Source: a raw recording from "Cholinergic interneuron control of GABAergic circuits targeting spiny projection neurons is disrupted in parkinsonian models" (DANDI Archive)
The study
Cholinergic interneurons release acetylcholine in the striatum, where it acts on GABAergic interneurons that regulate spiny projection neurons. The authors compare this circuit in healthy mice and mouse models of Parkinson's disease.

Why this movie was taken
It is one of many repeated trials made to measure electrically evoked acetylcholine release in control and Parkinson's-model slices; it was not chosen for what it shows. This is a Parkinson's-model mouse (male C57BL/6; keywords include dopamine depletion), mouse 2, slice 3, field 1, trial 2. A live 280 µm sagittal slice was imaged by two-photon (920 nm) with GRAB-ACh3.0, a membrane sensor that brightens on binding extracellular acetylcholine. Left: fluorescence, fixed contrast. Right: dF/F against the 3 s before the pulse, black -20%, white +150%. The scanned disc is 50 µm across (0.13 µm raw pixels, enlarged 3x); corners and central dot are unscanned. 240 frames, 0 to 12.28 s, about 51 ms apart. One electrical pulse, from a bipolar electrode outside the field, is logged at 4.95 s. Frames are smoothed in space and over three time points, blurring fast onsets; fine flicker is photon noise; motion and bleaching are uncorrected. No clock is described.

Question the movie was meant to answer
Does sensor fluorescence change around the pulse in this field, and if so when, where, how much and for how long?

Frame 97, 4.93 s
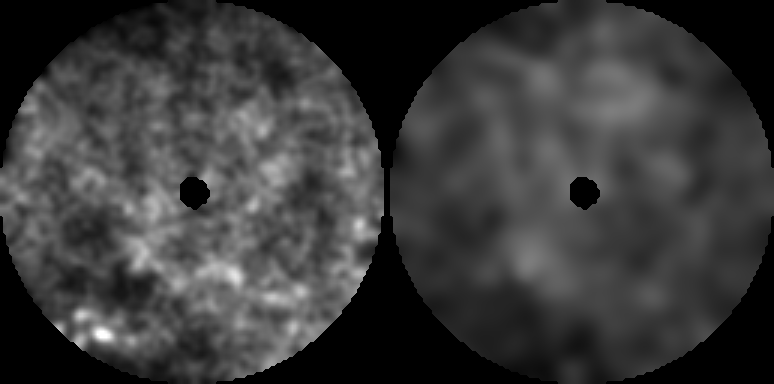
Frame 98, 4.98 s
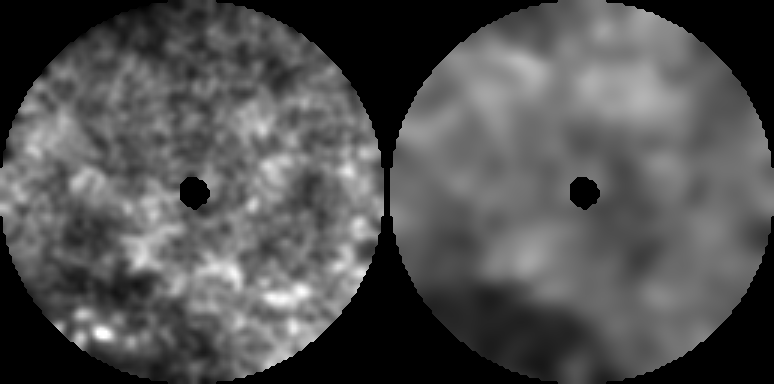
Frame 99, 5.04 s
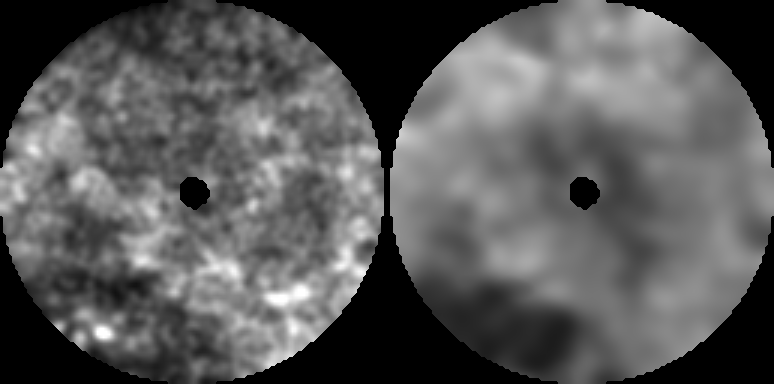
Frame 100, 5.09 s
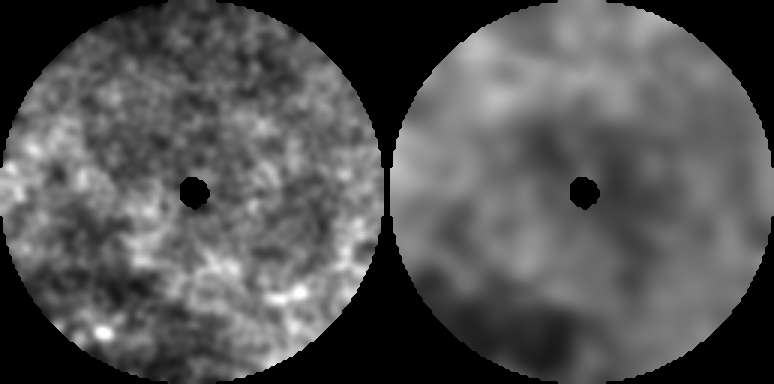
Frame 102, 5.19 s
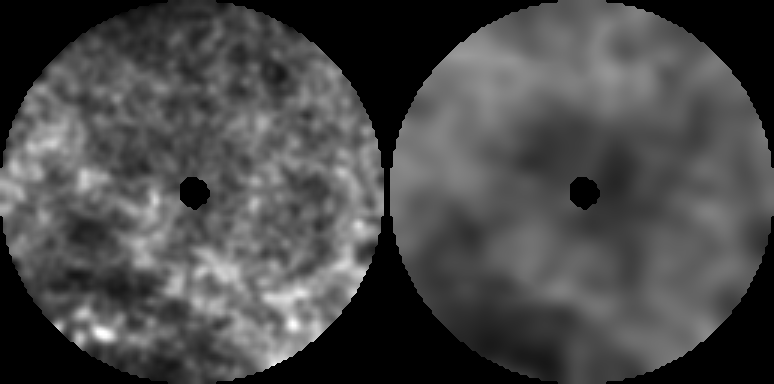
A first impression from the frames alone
A sharply bordered zone as bright as its surroundings at rest but with no acetylcholine response. Frames: the zone stays near zero dF/F while adjoining neuropil rises by 50% or more. Its border is abrupt and does not fill in during decay. Inference: its size, elongated outline and bright granules would fit a cell body with sensor retained inside the cell plus lipofuscin-like granules, or a vessel or fibre bundle with autofluorescent cells. A large interneuron cut by the field edge is possible but unproven. A true gap in release is the alternative, and would matter because some targets would then escape acetylcholine.

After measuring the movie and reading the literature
Bright patch that barely answers the acetylcholine pulse
In one of six brain-slice recordings, a cell-sized patch at the image edge glows as brightly as its surroundings but hardly changes when acetylcholine is released, most likely because its glow does not come from working surface sensor, though this was not tested.

What is missing comes first: nothing in this recording can identify the patch. There is no second colour, no saturating acetylcholine, no stain and no repeat of this field. The cause below is inferred from one patch in one of six fields.

The patch itself is real. When the pulse releases acetylcholine, most of the field brightens by about 55%. A 131 µm² region at the lower-left edge, holding the brightest granules, rises only 6%. None of 142 separate tiles, here or in five other movies, falls below 15%. The absolute change is almost missing too, at every matched baseline. Leaving out clipped pixels changes little, 6.5% against 54.5%. The same pixels respond in five other movies, so this is no fixed scan fault. Smoothing could blur the border and leak some signal inward, but cannot remove a response.

Two details need softening. The patch matches average field brightness, but it is granular, has a dim rim, and is brighter than its immediate neighbours. The border spans 3-4 µm, and while the core stays unresponsive, the outer 1-2.5 µm may rise late. A small shift of the tissue explains part of that, and I do not count it as shown.

In three of the five other movies, six large regions show a similarly small absolute response, and all six are dim at rest. They look like cell bodies without surface sensor, though none was stained. A hole in the response is therefore ordinary; the unusual part is the extra resting light, which none of the five repeats on this scale. If sensor in the patch behaves as it does nearby, about 61 of its 541 units respond and nearly nine tenths do not. That is an assumption, not a test.

The light could be autofluorescent granules or sensor trapped inside a cell. The nearest paper I opened, PMC10624656, shows granular green light in microglia of young adult mouse cortex. Against heavy lipofuscin here, one atlas treats two-month wild-type brain as putatively negative and another study saw none at six weeks. Fading is only marginally fast. I put a cell-sized structure with non-responding light at 80%, without choosing its source. A cholinergic interneuron fits by size alone.

A true gap in acetylcholine over working sensor is about 6%; it remains possible because acetylcholine was measured only through this sensor.

The passages of the source paper I read mention no such zone, and its figures could not be seen. What is left as new is a single unidentified example. Its practical meaning is modest: averaging over it slightly lowers the measured response.

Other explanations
(1) Autofluorescent cell(s) or vessel wall with lipofuscin-like granules, about 0.38 (part of the 0.8). For: discrete bright granules, no clear response, marginally fast fading. Against: brightness above local neuropil in a young adult. Test needed: second emission band; cannot be run.
(2) Cell body with sensor retained inside, about 0.37 (part of the 0.8). For: hSyn-driven AAV sensor, dim rim, cell size. Against: no responsive surface outline and no identified nucleus. A cholinergic interneuron fits by size only (15-25 µm).
(3) Fibre bundle with autofluorescent cells, about 0.05 (part of the 0.8).
(4) Real absence of acetylcholine over working sensor, about 0.06. For: acetylcholine is not measured independently of the sensor. Against: strong response a few µm away; the interior looks different; dim regions elsewhere show the same loss of absolute response.
(5) Sensor already saturated or desensitised, about 0.04. No calibration excludes it; a cell-shaped border makes it unlikely.
(6) Imaging or processing fault, about 0.02. Scan edge, motion, division and clipping tested.
About 0.08 unassigned.

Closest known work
Nearest: PMC10624656 (opened by passages): lipofuscin-like light seen with 488/525 nm in microglial lysosomes of young adult mouse cortex, small to moderate by P60-P90, later also in neurons. Same: granular green light in young brain that can mislead. Differs: fixed tissue, confocal, cortex, no sensor. Left as new: only one example of a bright, almost unresponsive patch in a live GRAB-ACh3.0 striatal recording, with its source unidentified.
PMC10067636 (opened by passages): autofluorescence absent at 6 weeks, present by 3 months in neurons, glia and endothelium but not pericytes. Fixed tissue, no sensor.
PMC11957193 (opened by passages): lipofuscin atlas; 2-month wild type taken as putatively negative, which counts against lipofuscin here.
PMC12711930 (opened by passages): iAChSnFR imaging of striatum in vivo, heterogeneous acetylcholine in 50 x 50 µm quadrats. Same: spatial heterogeneity. Differs: each quadrat is as large as this whole field.
PMC8878708 (opened by passages): review and model of striatal acetylcholine spread; cholinergic somata 15-25 µm. No silent zone in the passages read.
PMC9559200 (opened by passages): GPCR biosensor review with internal receptor pools; no GRAB-ACh retention measurement in the passages read.

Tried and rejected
Division artefact (absolute change also nearly absent). Clipping at the display ceiling (6.5% without clipped pixels). Chance low area (0 of 142 non-overlapping tiles below 15%). Fixed scan-edge fault (same pixels respond in five movies). Motion: a shift of about 0.4 px at the event can contribute to the late rim rise but cannot hide a 50% response. Delayed diffusion: suggestive, not established. Fading as proof of a different fluorophore: at the edge of the null range. Processing: time smoothing, spatial blur and 8-bit display were applied to the whole frame and would soften a border or leak neighbours' response inward; they could produce part of the 6% but not the missing response. Raw unsmoothed frames were not available. One script failed part way and was rerun.

